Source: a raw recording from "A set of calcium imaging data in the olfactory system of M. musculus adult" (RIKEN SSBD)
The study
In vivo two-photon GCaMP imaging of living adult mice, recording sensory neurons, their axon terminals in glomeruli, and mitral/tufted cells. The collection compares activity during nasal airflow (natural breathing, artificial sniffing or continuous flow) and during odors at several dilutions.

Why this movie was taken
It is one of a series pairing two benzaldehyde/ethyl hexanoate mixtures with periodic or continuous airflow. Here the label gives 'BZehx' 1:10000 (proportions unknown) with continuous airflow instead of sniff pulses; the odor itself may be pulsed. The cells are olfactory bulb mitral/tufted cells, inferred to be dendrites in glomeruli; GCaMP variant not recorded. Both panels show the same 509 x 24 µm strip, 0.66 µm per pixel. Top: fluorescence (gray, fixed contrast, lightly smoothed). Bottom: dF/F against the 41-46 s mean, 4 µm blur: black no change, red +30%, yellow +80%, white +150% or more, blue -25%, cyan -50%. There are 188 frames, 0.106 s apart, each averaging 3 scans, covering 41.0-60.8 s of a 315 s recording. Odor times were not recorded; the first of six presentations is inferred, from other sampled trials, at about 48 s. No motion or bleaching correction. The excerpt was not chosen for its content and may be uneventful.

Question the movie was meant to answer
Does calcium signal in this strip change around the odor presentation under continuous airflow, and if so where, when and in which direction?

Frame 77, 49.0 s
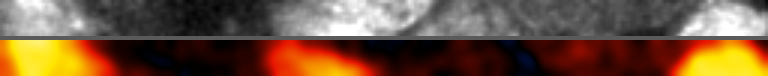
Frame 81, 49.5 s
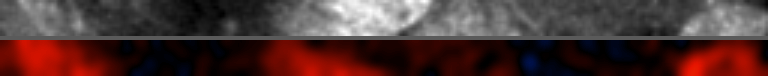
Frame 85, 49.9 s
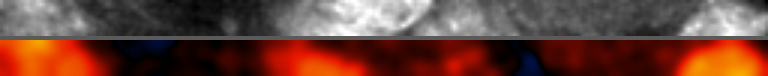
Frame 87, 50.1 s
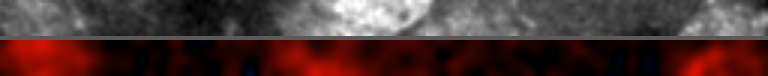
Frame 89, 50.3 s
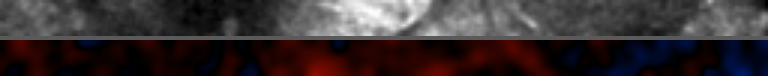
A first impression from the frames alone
Two odor bursts about 0.7 s apart under continuous airflow, with lags kept and no third burst. Seen: both ends reach about +80% near 48.8-48.9 s, fall to about +15-20%, then jump again at 49.6 s. The middle flank lags in both bursts. None of these fires a third burst, although the slower glomerulus stays active. Notes: other trials repeat the pair, 0.74 s apart under continuous and 0.64 s under periodic flow at the far end. Inference: a repeated pair under nominally steady flow needs a pulsed odor, residual nasal air movement or a circuit rebound that lasts only one cycle. Free-running breathing is unlikely because the timing repeats between trials.

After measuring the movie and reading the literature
Paired odor bursts despite nominally steady nasal airflow
In both recordings with air drawn steadily through a mouse's nose, four neighbouring odor-processing regions of the brain were activated twice, about 0.74 seconds apart; the cause is untested, but odor arriving in two waves is more likely than an echo made by the brain.

What cannot be tested comes first: no odor, pressure, valve or breathing trace exists, and no blank, duration series or axon-terminal recording was available. The pair is seen; its cause is untested.

The first odor presentation drives four regions of this strip of mitral/tufted dendrites twice. In movie 1 the left end goes 84, 21, 80%; the right end 71, 16, 69%; the flank 42, 12, 38%. Intervals are 0.69-0.75 s in 4 of 4 regions in each of 2 continuous movies, with 140 and 132 of 147 columns showing both bursts. Half-rise order is kept (0.92 and 0.88), although a cruder latency measure gave 0.54 and 0.09 and the flank lag in movie 3 is below a frame. The ends and flank have no third burst; the right-middle field has a slow one.

Could processing make this? Averaging three scans limits timing to about 0.1 s but cannot create two bursts separated by seven frames. The strip is one plane, so movement in depth was not measured; lateral shift is at most 0.5 um here, no consecutive frames are identical, and static structures stay put. The excerpt covers one of six presentations, so within-recording repetition is unknown.

Two of two periodic trials also show a pair, 0.62-0.67 s apart, as two 0.60 s sniffs within an odor pulse would. Continuous trials lack that rhythm, and no shared rhythm was found in 4 of 4 segments where an injected 2% one would be seen. This counts against residual breathing. Yet the first reader's argument that timing repeats is half true: the interval repeats, while left-end onset differs by 0.21 s between continuous trials and not between periodic ones.

I favour two waves of odor input, about 60%: regions restart together, in order and with the same spatial pattern (pixel correlation 0.95 and 0.86). Against a simple copy, the right-middle field is 1.53 and 2.32 times larger in burst 2 under continuous flow but 0.56 and 0.87 under periodic flow, and its third activation falls at 50.65 s in both continuous trials whatever the burst onset. These leave room for a rebound (about 20%) or an offset burst (about 13%), the latter weakened because the same pixels respond both times while published OFF responses are rare.

The nearest paper I opened, PMC3027679, found no slow rhythm in rats under continuous deodorized flow. What remains new is only a description from two trials in one field. The probable source paper was not readable.

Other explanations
1. Circuit or sensory-neuron rebound after one odor step, about 20%. For: no shared baseline rhythm in 4 of 4 continuous segments; deconvolved drive returns near zero between bursts, with an assumed 0.22 s decay; interval kept when onset shifts; right-middle gain change in 2 of 2 continuous movies. Against: near-equal second burst at both ends (0.87-0.97 of the first), no third cycle. Not testable without terminals or a duration series.
2. Onset plus offset burst of an odor pulse of about 0.7 s, about 13%. For: exactly two bursts then undershoot; larger second burst in right-middle, 2 of 2 continuous and 0 of 2 periodic movies. Against: the same pixels respond both times (0.95, 0.86) in the same order, whereas PMC3578271 found OFF responses in 3% of cells and 2% of glomerular regions. Pulse length unknown.
3. Mislabelled airflow, under 3%: 1.67 Hz rhythm absent in 2 of 2 continuous movies.
4. Motion, saturation, splicing, averaging, about 2%.
5. Other, about 2%.

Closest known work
Nearest opened: PMC3027679 (Courtiol 2011; passages): double-tracheotomised rats; 27 trials in three rats with continuous deodorized flow at 200-800 ml/min never showed a slow LFP rhythm; it cites mitral cells firing continuously under continuous flow. Same: flow control, no baseline rhythm. Differs: rat, LFP, no odor in that test. What is left as new is only the description: two bursts about 0.74 s apart in 2 continuous-flow odor trials of one mouse bulb field; no new mechanism.
PMC3432043 (opened, passages): cites absence of slow patterning during continuous odor; a pair under truly steady odor would conflict.
PMC3578271 (opened, passages): OFF calcium responses that track odor duration; rare.
PMC8578712 (opened, passages): transients linked to successive artificial inhalations; matches the periodic pair.
PMC7378796 (opened, passages): sniff-locked M/T calcium signals in mouse; no pair found in the passages.
PMC13330860 (opened, passages): human bulb theta within one sniff; different species and signal.
PMC5719977 (not opened; abstract): mitral cells adapt to continuous odor.

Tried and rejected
- Shared baseline rhythm at the burst interval: spectrum, phase folding and autoregressive null, negative apart from a non-significant one-domain hint. The same spectrum found the sniff rhythm in periodic trials.
- GCaMP decay alone: rejected by sharp re-rises.
- Motion: two registrations (movie 4; all movies) gave large apparent shifts because their windows included responding pixels. Restricting to static features gave at most 0.25 block in movies 1-3 and 0.75 in movie 4.
- Centroid latency order gave Spearman 0.54 and 0.09 in continuous movies, against the lag claim; it is sensitive to window and decay, and half-rise gave 0.92 and 0.88. Both are reported.
- Second middle domain excluded from intervals: its second burst is weak or absent in movies 2-4.

